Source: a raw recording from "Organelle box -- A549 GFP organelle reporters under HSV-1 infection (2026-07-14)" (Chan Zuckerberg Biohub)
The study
Live A549 human lung adenocarcinoma cells, each well carrying one GFP-tagged organelle marker, are left uninfected or infected with mCherry-tagged herpes simplex virus 1 at MOI 3 and imaged by spinning-disk confocal every 3 h.

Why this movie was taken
It is one field of an uninfected control well (A5), a comparison for infected wells with the same marker (18 control and 32 infected fields). It was not chosen for what it shows. Four panels show one field: top left, GFP-tagged PNPLA2, a marker for lipid droplets; top right, label-free phase, one plane; bottom left, the virus's mCherry channel, one plane (no virus was added here); bottom right, Hoechst (DNA), one plane. There are 7 frames, at 0, 3, 6, 9, 12, 15 and 18 h after virus was added to the infected wells; 0.351 µm per pixel. GFP is a maximum projection that may not span the whole cell depth, so height is lost. Fluorescence is reduced in size and shown at fixed contrast with gamma 0.7; the brightest parts can saturate. Bleaching, drift and focus are uncorrected. Cells can move, divide or detach unseen between frames.

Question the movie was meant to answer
Without virus, what do the PNPLA2 signal, the cells and their nuclei look like over 18 h, and what, if anything, changes?

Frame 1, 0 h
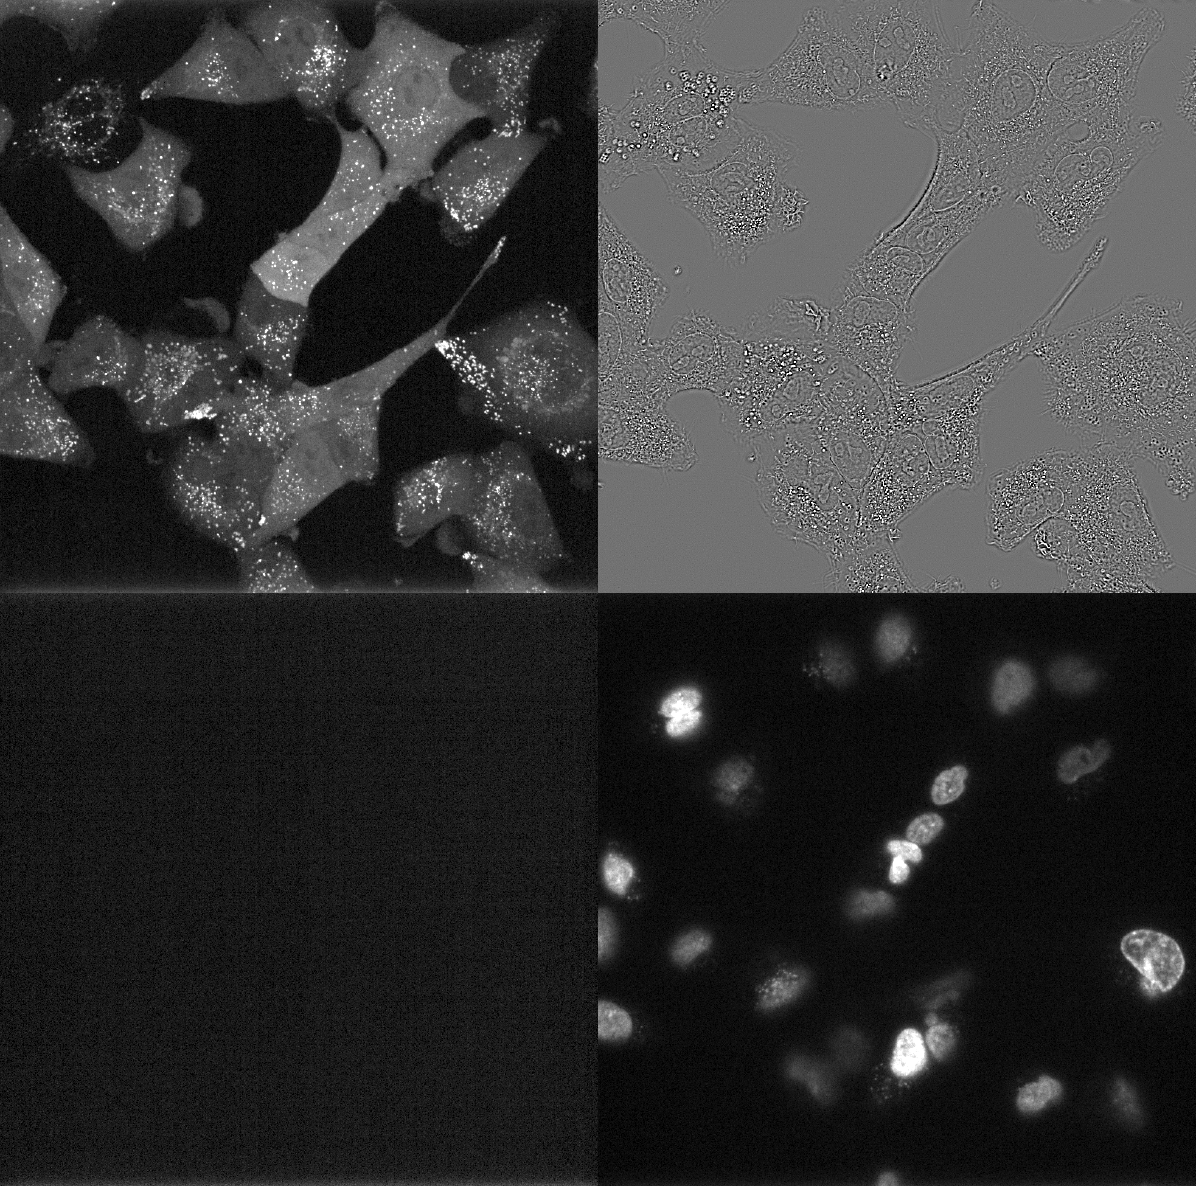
These A549 cells, from a lung tumour with alveolar type II features, store neutral fat in lipid droplets. PNPLA2 (ATGL) is the lipase that begins breaking that fat down: it moves between cytosol and droplet surface and cuts the first fatty acid from triglyceride, feeding membrane synthesis, signalling and mitochondrial oxidation. In other cells, ABHD5 activates it and G0S2 restrains it. The tag reports where the lipase is, not its activity. This well asks how much droplets, cells and nuclei vary without HSV-1.

At the start, the cells are spread and attached in loose islands with open space for migration or growth. PNPLA2 marks many small puncta, often clustered beside the nucleus, over a diffuse pool whose level differs greatly between neighbours, probably through unequal expression. A few cells carry denser or larger deposits, including one row along the margin of a large spread cell; coarse granules in phase suggest that one upper-left cell is unusually vesicle- or droplet-rich. Most nuclei are smooth interphase ovals without clear mitotic figures, but some are paired, lobed or notched, and one is very large, as expected in an aneuploid tumour line. Faint Hoechst specks outside some nuclei are unexplained. The mCherry channel shows only background, consistent with no infection.

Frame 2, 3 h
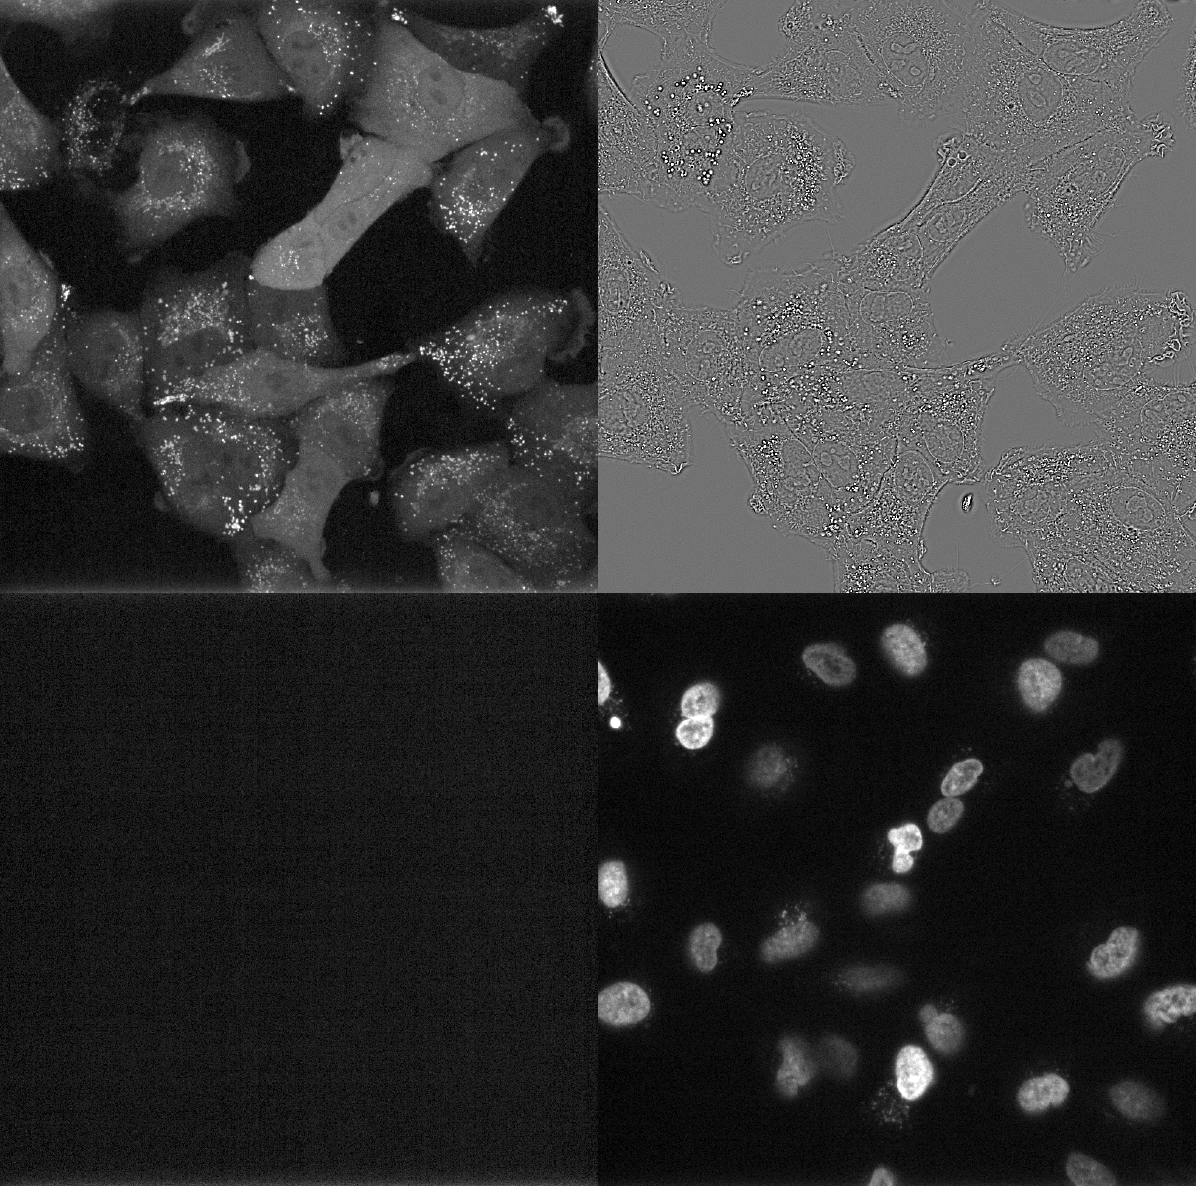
Without virus, these cells keep migrating while their droplet-bound lipase dims. PNPLA2 puncta stay about as dense per cell area, but their summed signal falls by roughly a third, while the diffuse pool falls only about a tenth. The spots are no wider, so blur is unlikely, and bleaching should dim both pools alike. Lipase leaving droplets or shrinking droplets would fit, but neither was measured.

The elongated cell has moved its body and withdrawn or redirected its long process, which now ends against its right-hand neighbour, probably through actomyosin contraction and loss of adhesion at the tip. Cells have also moved in at the left edge; one carries a round, very bright Hoechst body about 4 µm across beside its nucleus, perhaps a micronucleus or engulfed debris.

In the right-hand group, the very large nucleus is gone, and two smaller, indented nuclei lie in adjacent cells. Unseen mitosis or movement across the field edge could explain this. The nearby row of PNPLA2 deposits has become a looser scatter.

The granule-rich cell keeps its paired nuclei. Its coarse granules are more prominent in phase yet its PNPLA2 signal is not, so they may be vacuoles or lipase-poor droplets. Most nuclei look sharper, probably from focus or Hoechst uptake. mCherry remains at background.

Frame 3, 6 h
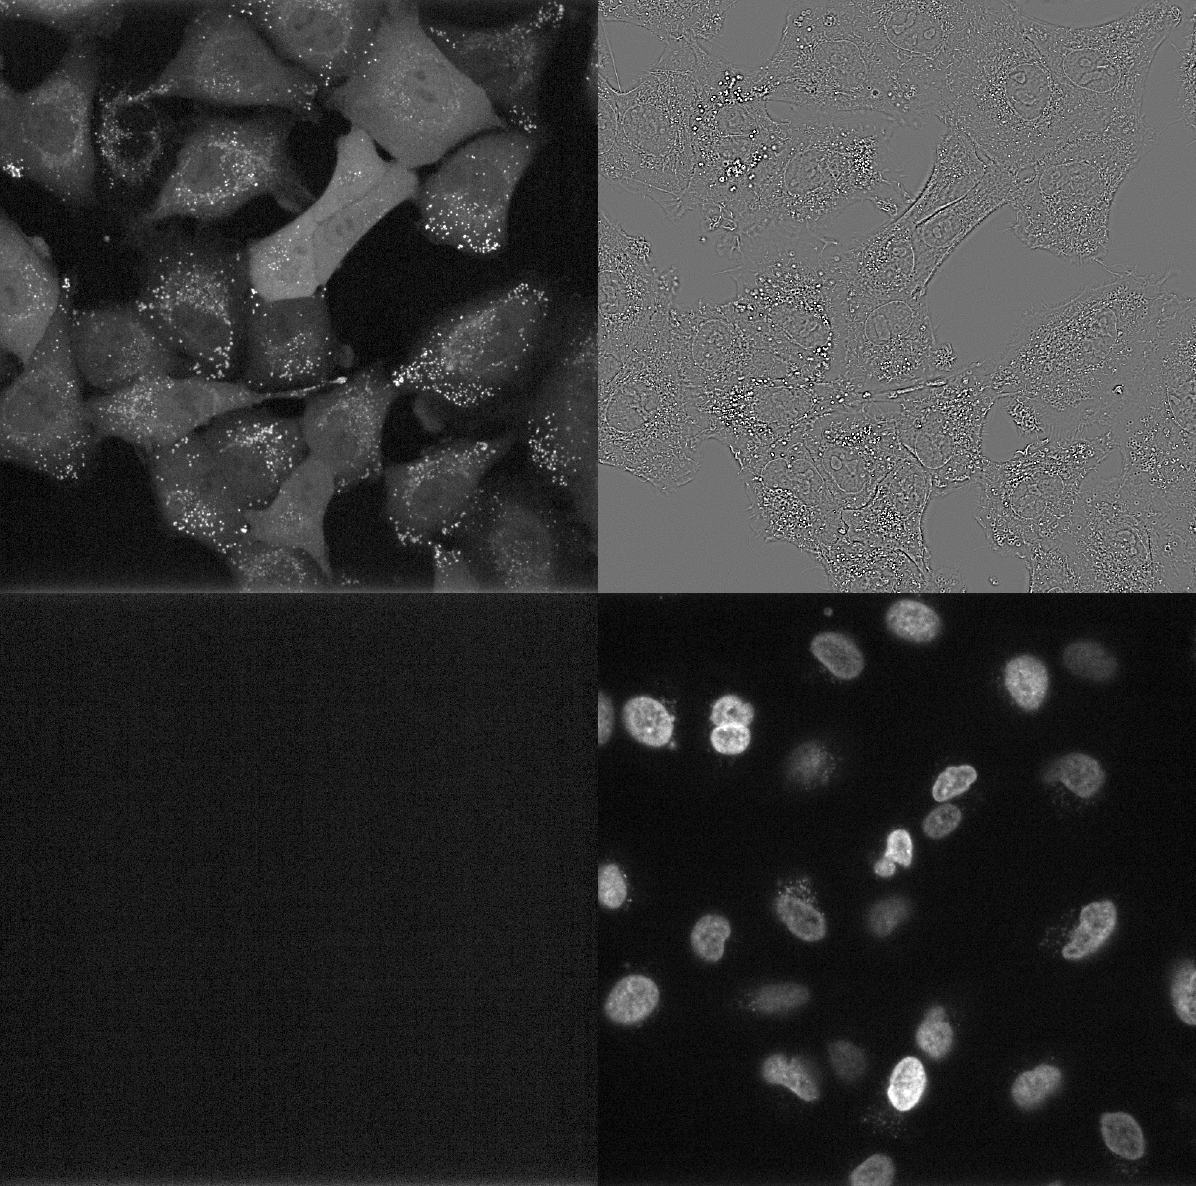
Without virus, the cells go on crawling and pulling on one another, and their droplet pools travel with them. The elongated cell has let go of its right-hand neighbour and crawled away from it: its nucleus has moved about 30 µm, and the process follows behind, thinner but still more than 50 µm from tip to nucleus, with a free tip beside a new gap. The process therefore behaves like a trailing tail whose adhesion failed and which is dragged along with the body. The cell at the left edge has moved fully into view, with a PNPLA2-rich cluster at its outer margin; the bright Hoechst body seen there at 3 h is no longer in the plane. The granule-rich cell has been displaced ahead of it, perhaps pushed, with its granules now split into two groups.

In the lower cluster, peripheral PNPLA2 puncta have regrouped into two patches near two separate nuclei. Motor-driven transport or the cells' own reshaping could do this; neither shows a change in lipolysis.

The lobed nucleus in the PNPLA2-bright group persists while its cell stays spread, so it is more likely a stable abnormality than a dying nucleus. No mitotic figures are visible, and mCherry stays at background.

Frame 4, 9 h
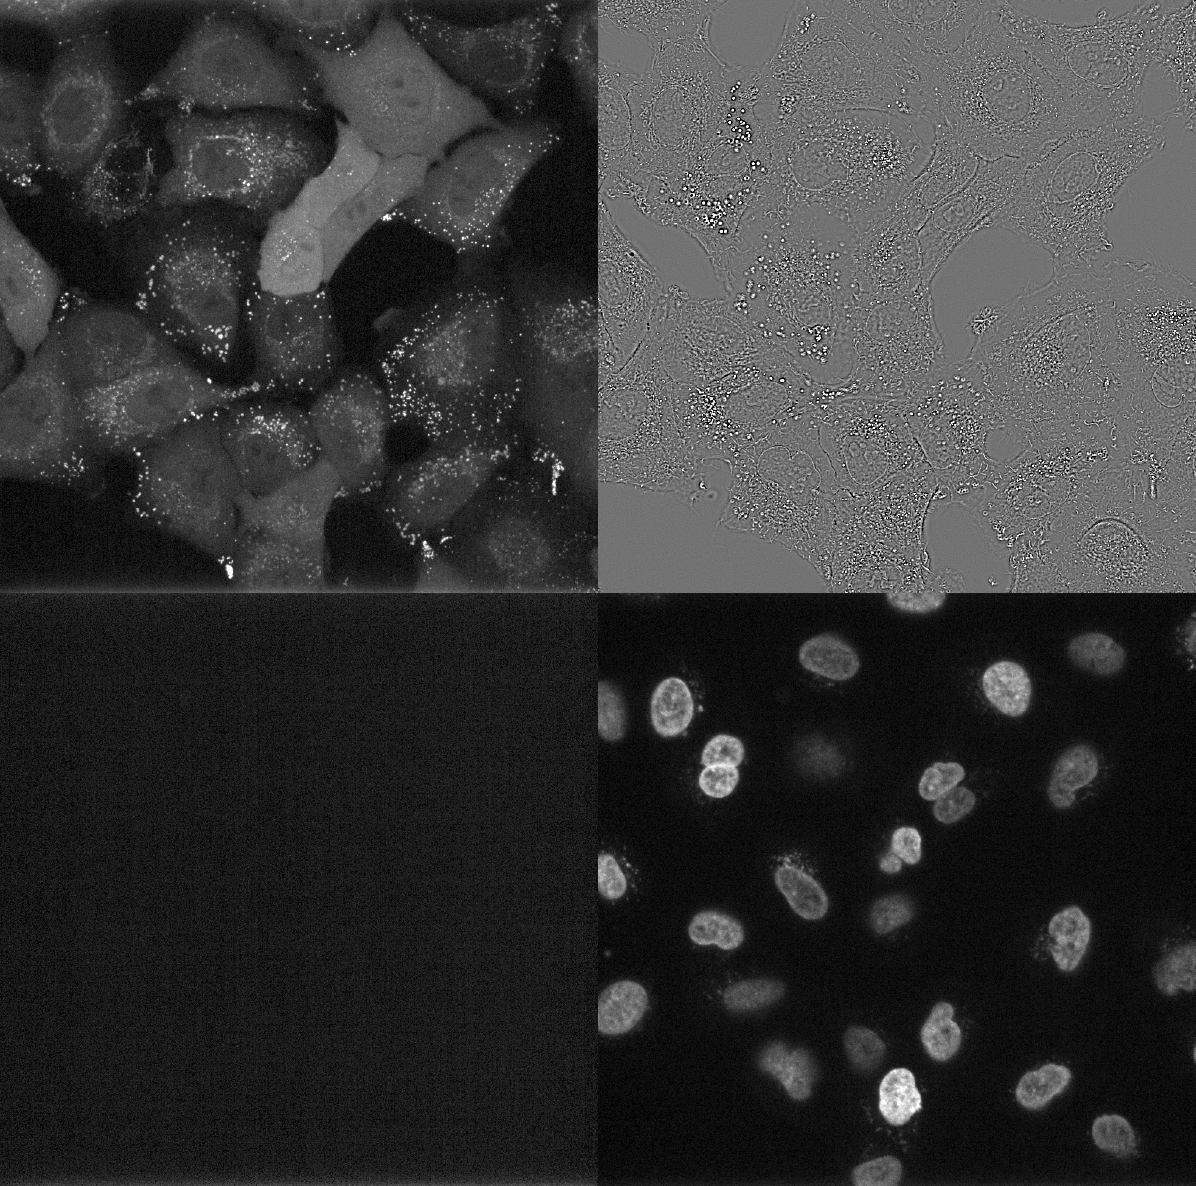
Without virus, the cells keep contracting and spreading, and their nuclei reshape with them. The elongated cell has slowed and drawn its trailing process in to a short stub tipped with PNPLA2 puncta, now about 40 µm from tip to nucleus, which fits tail retraction. The spindle-shaped cell to its right has done the opposite: it has broadened, its PNPLA2 puncta have dispersed over a wider area, and its nucleus has become rounder. Cytoskeletal forces probably drive both changes.

In the cell beside the granule-rich one, PNPLA2 puncta have ringed the nucleus since 3 h; part of that ring has now tightened into a thin, nearly continuous line along the nuclear edge, suggesting that lipase or droplets have settled on membranes there. The granule-rich cell still has coarse phase granules without matching bright PNPLA2, whereas in the cell below it PNPLA2 is almost three times brighter on the granules than beside them. Phase granules therefore probably include more than one kind of organelle.

Two nuclei in the PNPLA2-bright group now lie side by side, and the lobed one persists beside them. I see no mitosis or nuclear fragmentation, and mCherry remains at background.

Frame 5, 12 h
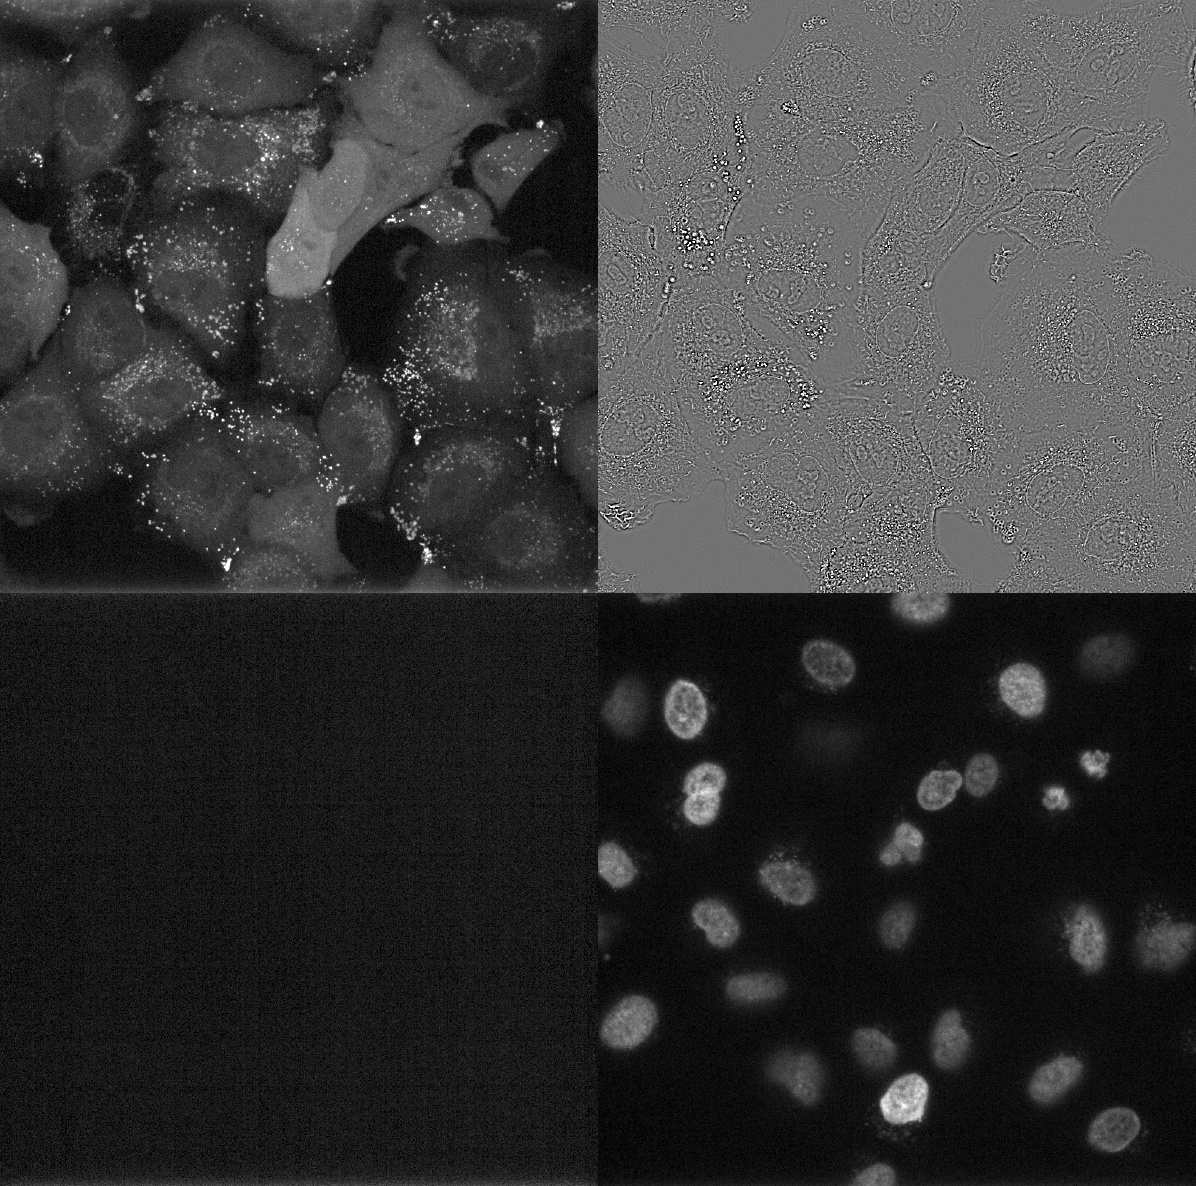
Without virus, at least one cell has completed mitosis. The right-hand cell that had a single notched nucleus at 9 h is replaced by two small, attached cells, each with a compact, crinkled nucleus, as expected when chromatin decondenses in late telophase or early G1. Two intact, similar daughters argue against apoptotic fragmentation. Both carry PNPLA2 puncta, so droplet-associated lipase was inherited by both, probably as the organelles were dispersed through the dividing cytoplasm. Rounding and chromosome separation fell unseen within the 3 h.

Elsewhere, remodelling continues. The elongated cell has nearly lost its stub, has stopped travelling, and now carries a ring of phase granules and PNPLA2 puncta around its nucleus. In the cell beside the granule-rich one, the thin nuclear line of PNPLA2 has broken up into separate puncta, but these still surround the nucleus, so only the tight outline was short-lived. The lobed nucleus again shows three lobes, as at 0 h, and its cell remains attached. mCherry stays at background.

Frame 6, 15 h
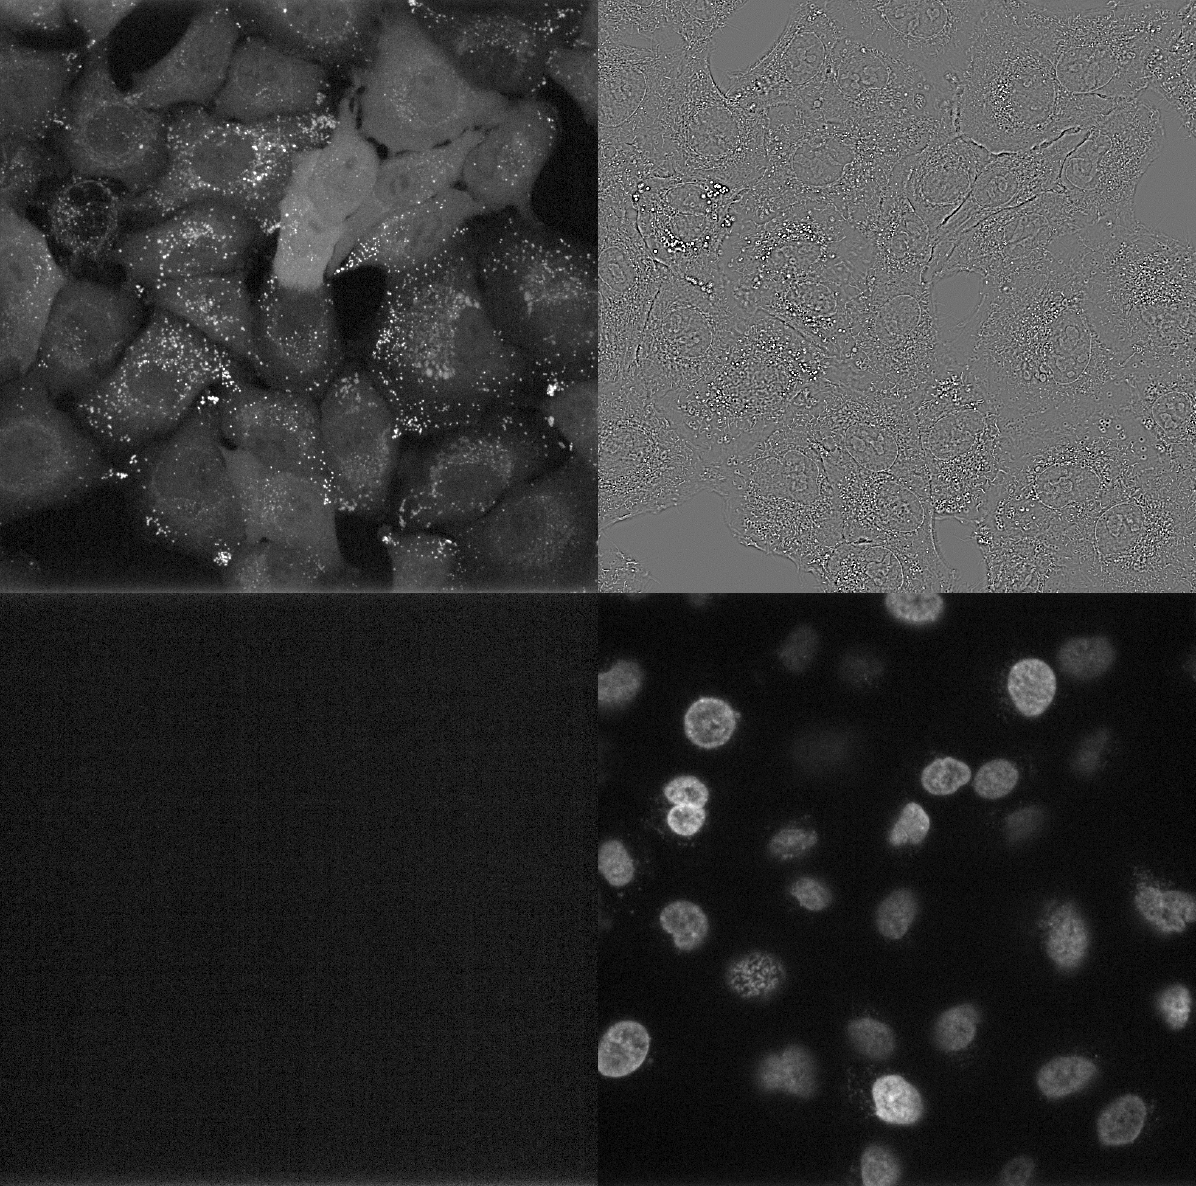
Without virus, the population is cycling, with several cells at different stages. The formerly elongated cell, which withdrew its process and stopped travelling, is now preparing to divide: its nucleus, smooth at 12 h, has resolved into separate chromatin threads within an oval outline, as in prophase, when condensin compacts the chromosomes. The cell is still spread, with PNPLA2 puncta scattered around the nucleus, so it has not yet rounded. The earlier retraction may have been ordinary migration rather than early mitotic rounding, because it began many hours before.

Just above, a PNPLA2-rich cell with one nucleus has become two adjoining cells with smaller nuclei, both carrying puncta; division is the likely explanation. A similar replacement near the top edge is probably another division, although migration could mimic it. The daughters first seen at 12 h have spread, and their nuclei have enlarged, smoothed and dimmed, as expected when chromatin decondenses and nuclei flatten in G1. This supports mitosis over apoptosis.

The three-lobed nucleus is now only notched, perhaps because it has turned relative to the image plane. The granule-rich cell keeps its paired nuclei, with granules and faint PNPLA2 puncta now ringing them. mCherry remains at background.

